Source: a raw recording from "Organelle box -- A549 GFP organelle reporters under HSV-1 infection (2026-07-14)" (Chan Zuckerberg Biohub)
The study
Live human A549 lung adenocarcinoma cells, each well carrying one GFP-tagged organelle marker, were left uninfected or infected with mCherry-tagged herpes simplex virus 1 (MOI 3) and filmed by spinning-disk confocal. With this marker there are 18 control and 32 infected fields.

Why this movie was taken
It is one of many fields in an organelle imaging collection, a control for the infected wells, and was not chosen for any event. Four panels show the same field. Top left: GFP labelled ATG101 (autophagosome formation sites), but the name is doubtful; the pattern matches EDC4 (P-bodies) on other plates, so lines may have been swapped. Top right: label-free phase, one plane. Bottom left: viral mCherry, one plane; no virus was added here. Bottom right: Hoechst (DNA), one plane. Seven frames, 0 to 18 h, every 3 h; time zero is when virus was added to the infected wells. 0.351 µm per pixel. GFP is a maximum projection that may not span the cells' depth. Fluorescence has gamma 0.7 and fixed contrast; bright parts can saturate. Bleaching, drift and focus are uncorrected. Cells can move, divide or detach unseen between frames.

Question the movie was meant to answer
Without virus, how do the GFP pattern, cell shape, cell number and nuclei behave over 18 h, as a baseline for infected wells?

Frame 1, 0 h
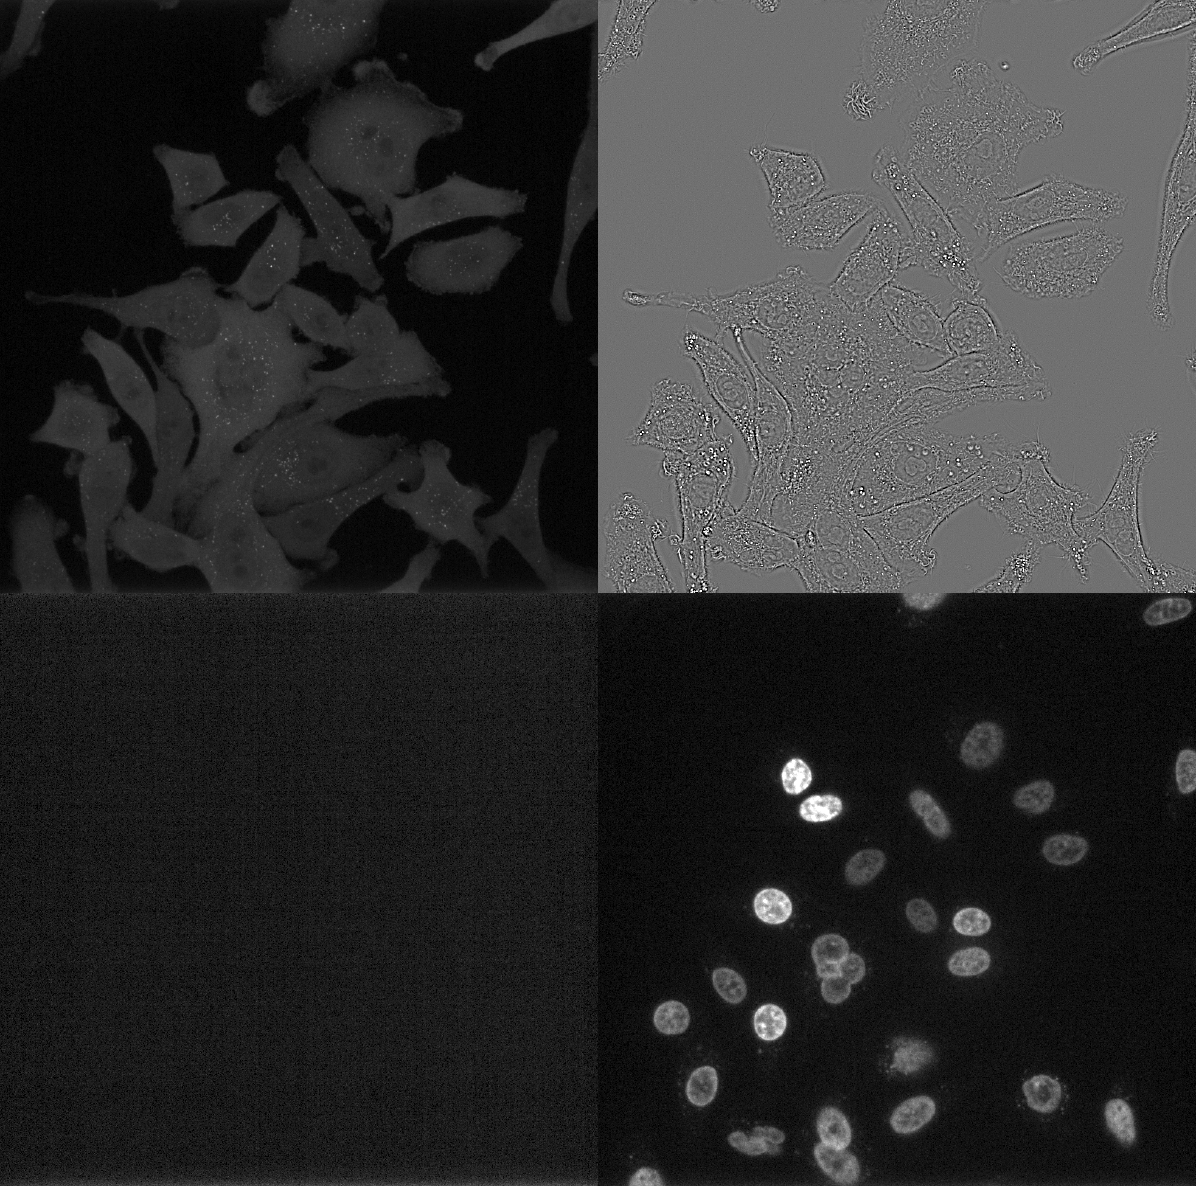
These uninfected A549 cells, a lung adenocarcinoma line, are attached, spread and in a mixed state of shape and ploidy, which sets the baseline for the infected wells. They form a loose island with open substrate around it. Some are spindle-shaped with long tails, while others are broad and flat with ruffled edges, as expected of motile epithelial tumour cells below confluence.

The tagged protein is mostly diffuse in the cytoplasm, with small discrete puncta in many cells, most obvious in the large ones. If it is EDC4, a scaffold of the mRNA-decapping machinery, the puncta are P-bodies, condensates of RNA and protein that growing cells normally contain. If it is ATG101, part of the ULK1 complex, they would mark autophagosome initiation sites. One frame cannot decide between these.

Most nuclei are smooth ovals with textured chromatin, and I see no clear mitotic figure. One very large cell in the island holds a cluster of unequal nuclei, and another nucleus lower down is lobed, probably from earlier failed or faulty divisions. Two neighbouring small cells share unusually strong Hoechst signal; they may be sisters, though dye uptake also varies between cells. The mCherry channel shows only background, consistent with no virus. The series now tests how far puncta, shape, number and nuclei change without infection.

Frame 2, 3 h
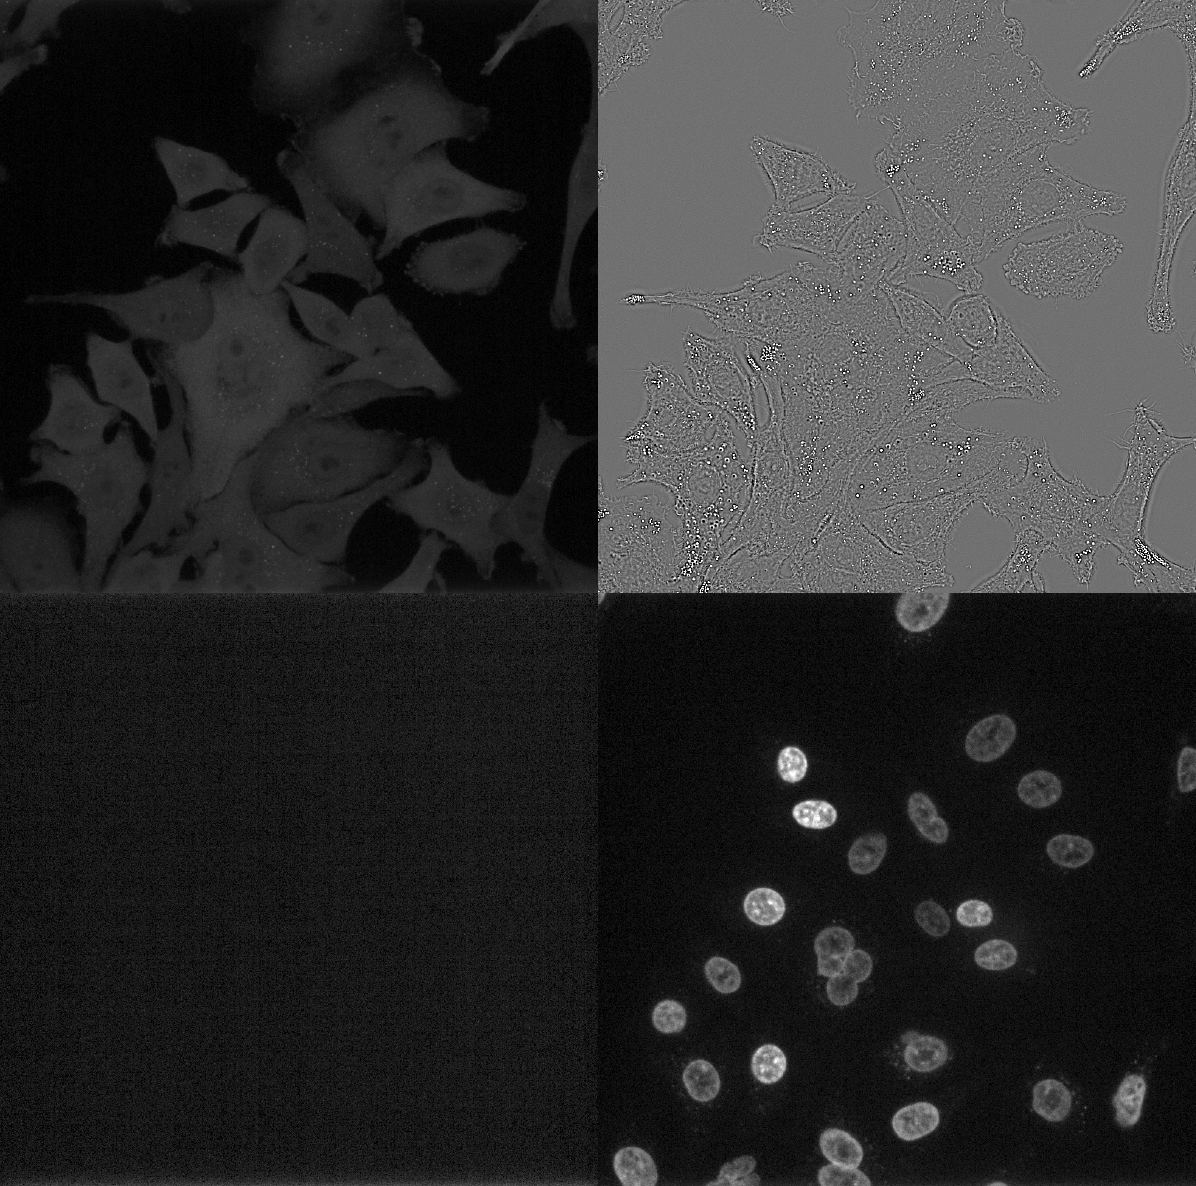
The uninfected cells are spreading and flattening rather than dividing. Several cells at the island's lower left broaden over open substrate, and in the upper part a very large cell extends down to meet its neighbour. Spindle cells shorten and widen, probably through actin-driven protrusion and new adhesions, perhaps still recovering from handling. A few nuclei, mainly in the upper cells, widen by roughly 10 to 15%, as expected when spreading flattens them, while most hardly change. One blurred nucleus is now sharp, so focus also shifted.

I see no condensed chromosomes and no new sister pair in the field interior. The large cell keeps its cluster of unequal nuclei, so these are a stable abnormality, not a division in progress. A nucleus in an elongated cell now has a clearer waist, probably from nuclear shape or orientation.

GFP puncta fall to about a quarter of their earlier number per cell area, while the diffuse cytoplasmic signal drops by only about a tenth. Uniform bleaching alone would hardly remove puncta so selectively, so they either dissolved or blurred with a focal shift. Refractile granules now gather in clumps, possibly lipid droplets or endolysosomes. None of this needs virus.

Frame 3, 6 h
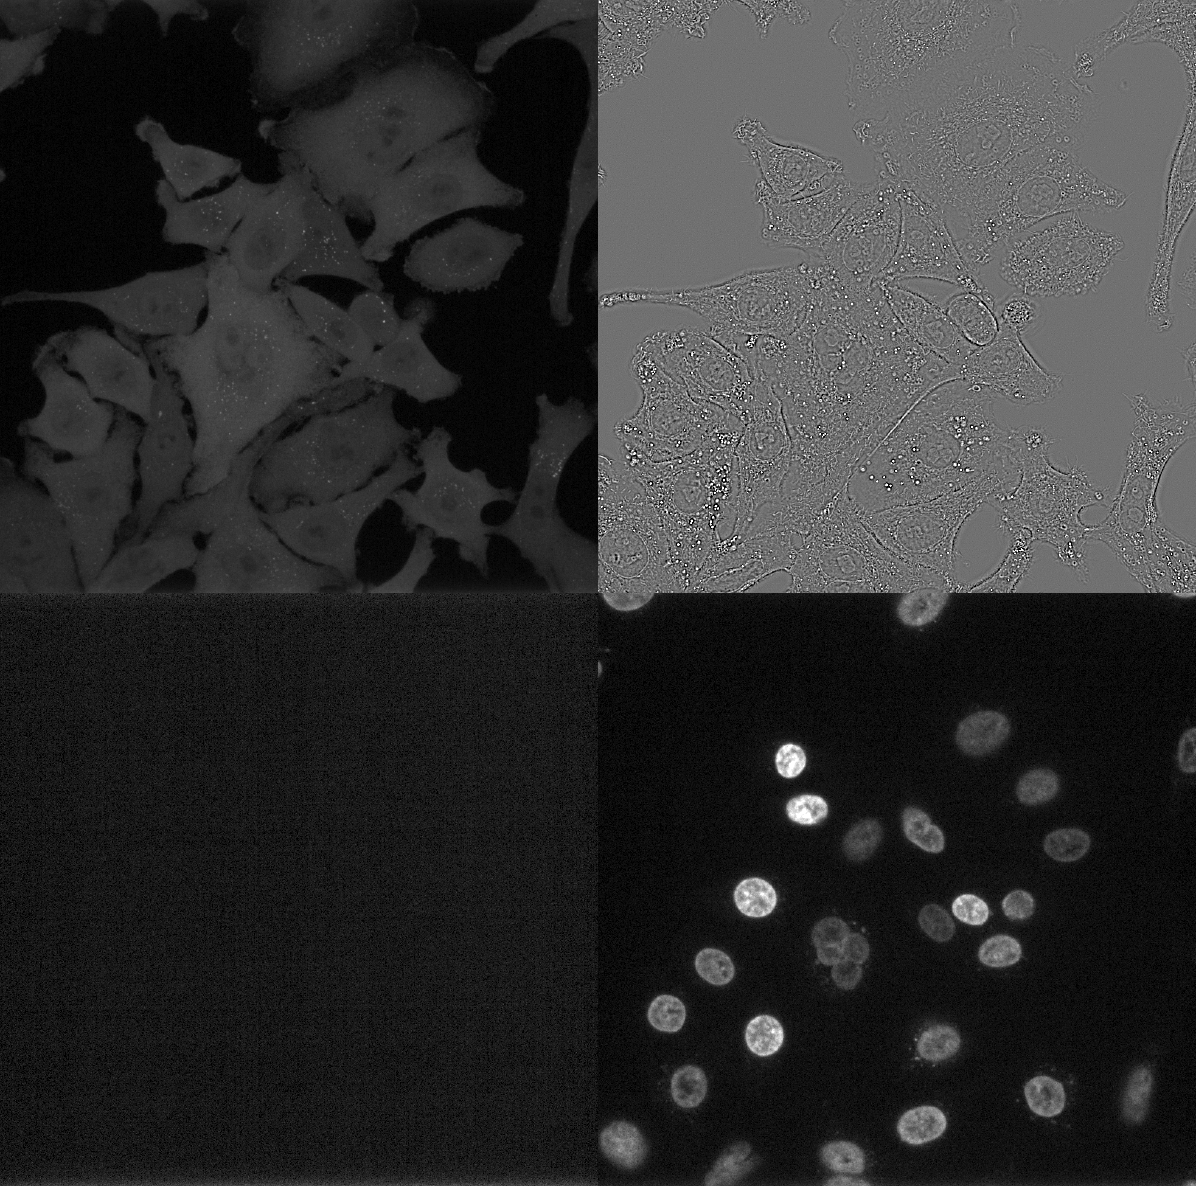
The uninfected cells keep crawling and spreading, so the island is remodelled by movement, with no mitotic figure visible. A compact cell in its upper part broadens and fills gaps between neighbours. A lower-left cell shifts up and sends out a broad lamella, and the spindle cell's tail lengthens, as expected of protrusion and adhesion turnover.

An extra small nucleus appears at the island's right edge, under a rounded, granular cell barely larger than the nucleus and weak in GFP. The neighbouring nuclei persist at similar size, so division is unlikely. A loose cell probably settled or moved there, and its rounded form could mean recent attachment or stress.

GFP puncta are clear again in the large multinucleate cell and others. Reversal argues against bleaching alone for their earlier fading; focus or real condensate turnover remain possible. Large refractile droplets now stand out around a nucleus in the lower island, probably lipid or vacuoles. The multinucleate cluster is stable.

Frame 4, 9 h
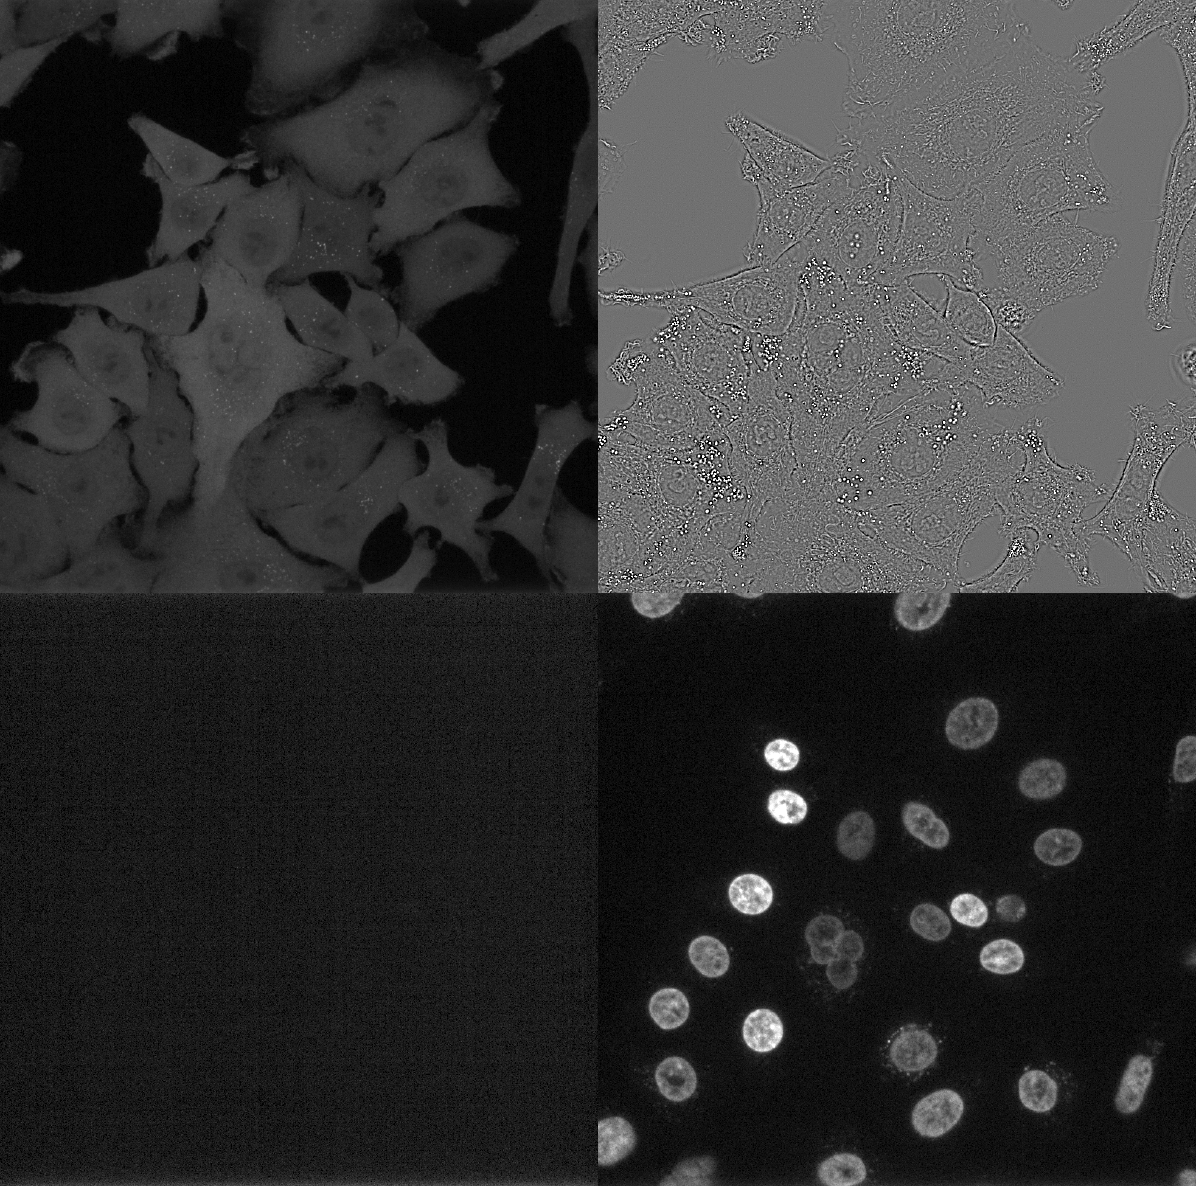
The uninfected cells go on closing gaps by spreading and crawling, again without visible division. The previously isolated oval cell at the island's right flank loses its spiky outline, stretches and now touches its upper neighbour. The droplet-rich cell in the lower island broadens into a rounded sheet, and its nucleus looks larger and rounder, consistent with flattening, though focus may contribute.

That cell's refractile droplets move from around the nucleus toward its edges, while droplets in and around the multinucleate cell gather in clumps, probably through transport on microtubules. Extranuclear Hoechst specks become clearer around several nuclei. They may be dye trapped in lysosomes or mitochondrial DNA; fragmentation is unlikely because the nuclei stay intact.

The small rounded cell has not spread, and its nucleus is dimmer and patchy, so it is probably failing or out of focus rather than settling in. GFP puncta persist in the multinucleate cell and several others, consistent with a maintained baseline population of assemblies.

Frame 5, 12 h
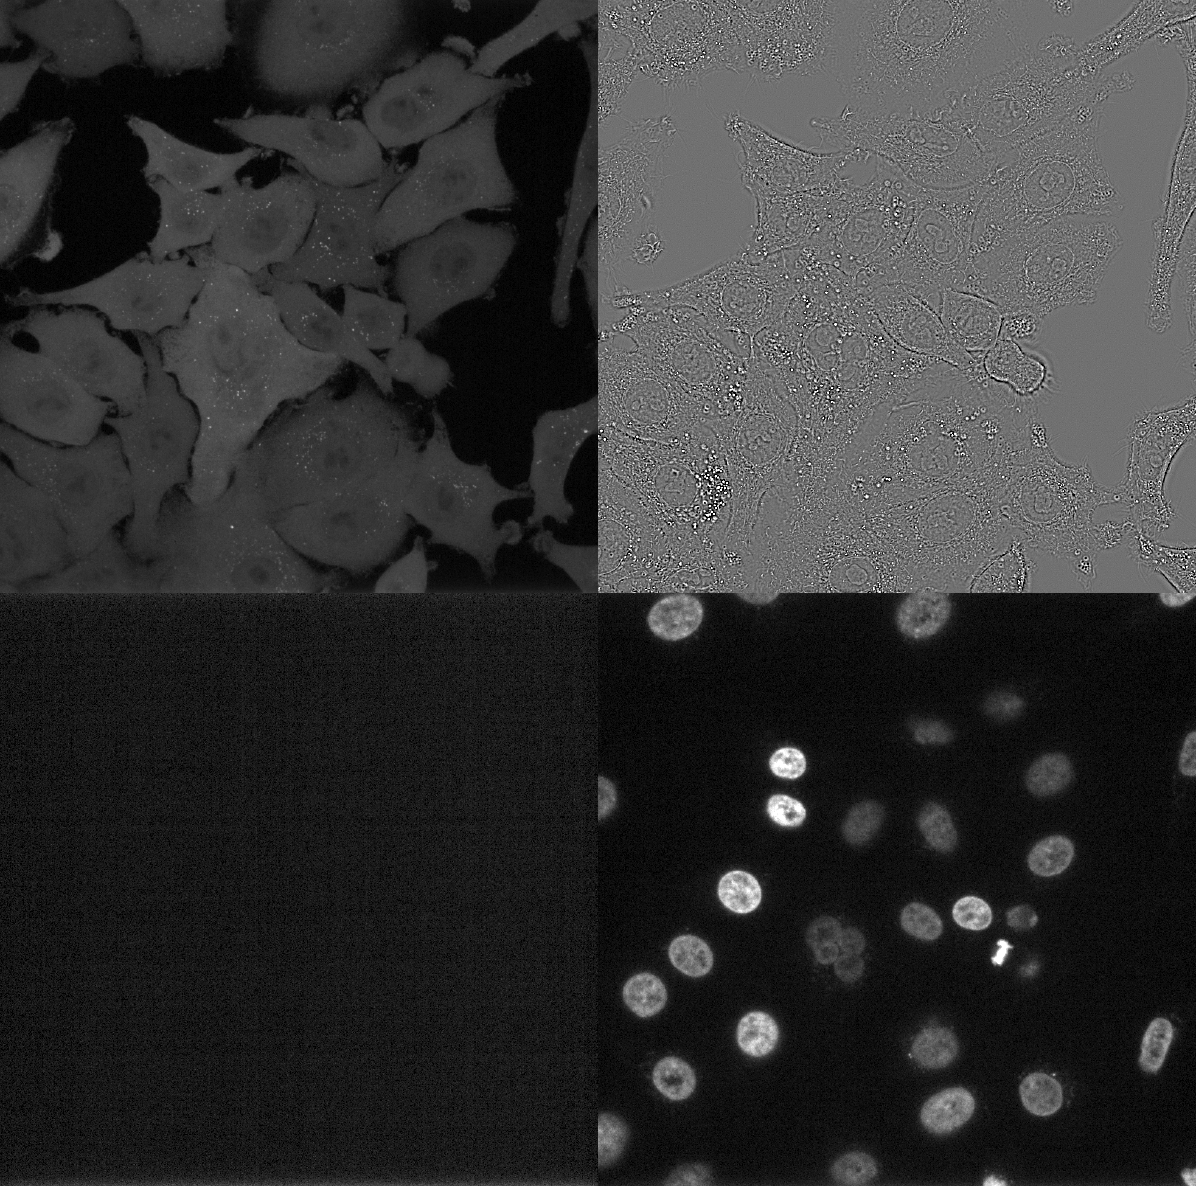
The uninfected cells are now dividing. The broad flat cell at the island's top has been replaced by two smaller cells side by side, each with its own nucleus, so it very probably completed mitosis and cytokinesis unseen. Both daughters have already respread and both contain GFP puncta, so these assemblies either persisted through division or re-formed. Their nuclei look blurred, perhaps because they still sit higher.

At the right flank, a previously spread cell has retracted into a peanut shape with a waist, so it is in anaphase or early telophase with a cleavage furrow already drawing in. One chromosome set is a compact, very bright bar in the inner lobe; a faint, blurred patch about 10 µm away in the other lobe is probably its sister set, out of focus. Only about one punctum remains in this cell. In U2OS cells P-bodies disassemble around nuclear envelope breakdown and reassemble after mitosis (PMC3534667), which would fit EDC4 but does not prove it. The neighbouring small cell still has not spread, and its nucleus is patchier, favouring decline.

Cell number here also rises by migration, as a cell enters from the left. Earlier quiet frames therefore did not mean arrest; mitosis can fit between three-hour samples.

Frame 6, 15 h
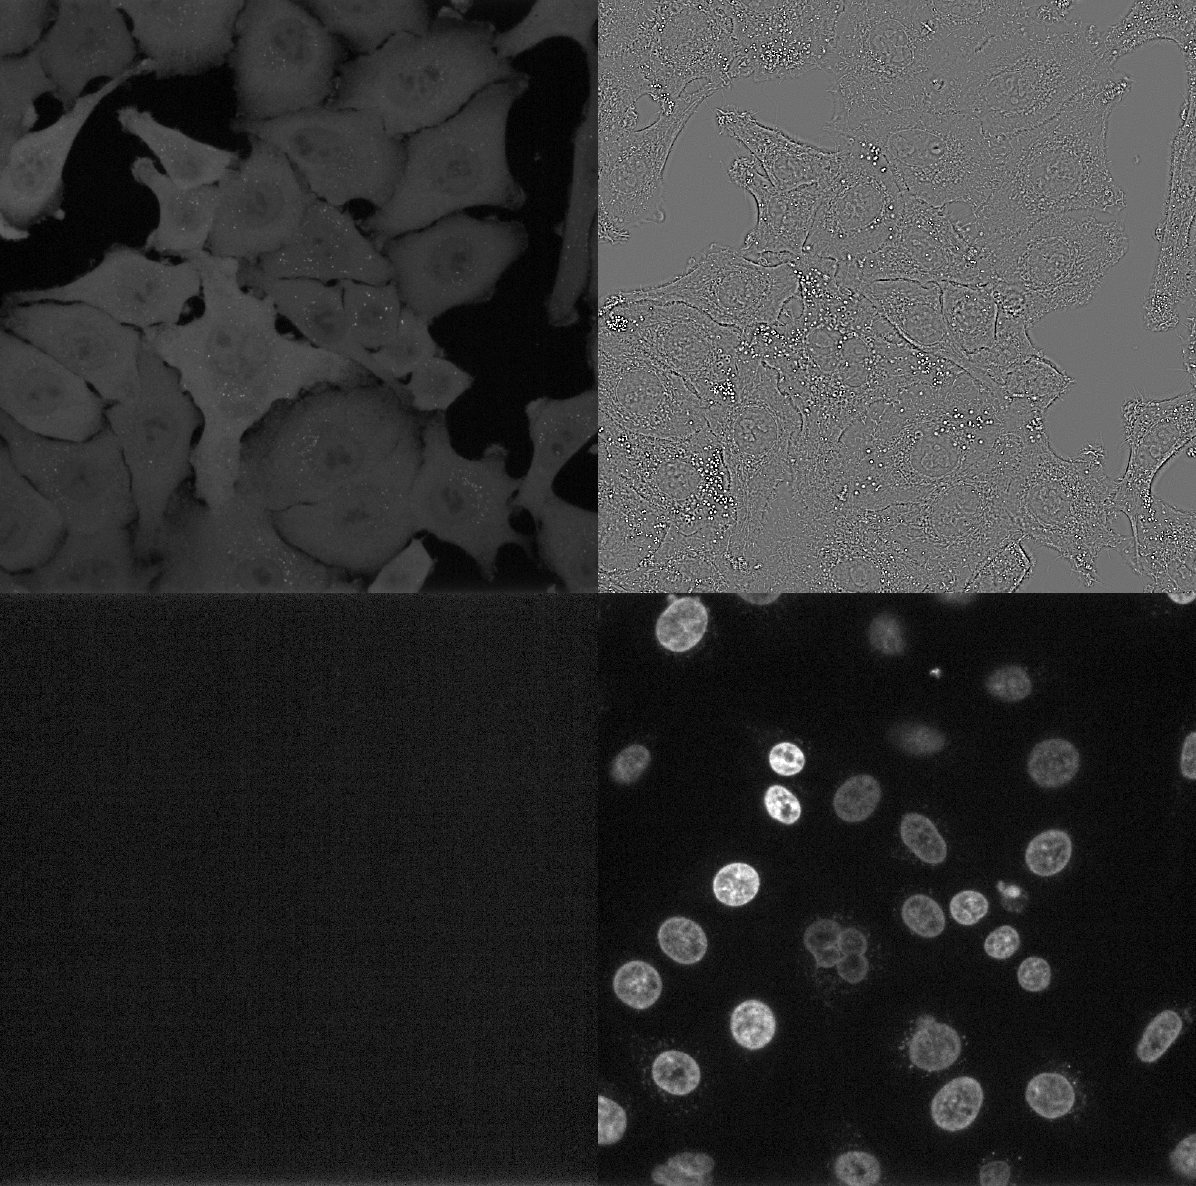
The uninfected cells keep dividing. The very large cell at the top of the field has been replaced by two cells with a boundary between them, and its single broad nucleus by two smaller ones, so it probably divided unseen since 12 h. A small bright Hoechst fragment lies between these daughters and the cell below, perhaps a lost chromosome piece or debris. At the right flank, the mitosis caught at 12 h has finished: its chromosomes have become two small, similar, evenly textured nuclei, each in its own small spreading cell, so they decondensed inside new nuclear envelopes and that cell did not die.

The small rounded neighbour is instead dying, probably by apoptosis. Its DNA has collapsed into a bright, irregular clump beside a dim remnant, and its body has shrunk to a granular remnant. Uninfected wells therefore have some background death.

The earlier upper daughters have flattened against their neighbours, closing gaps. GFP puncta are fewer in many cells while the diffuse cytoplasmic signal is almost unchanged, so bleaching alone is a poor explanation; focus or real disassembly remain possible. The multinucleate cluster persists, with clearer extranuclear Hoechst specks.

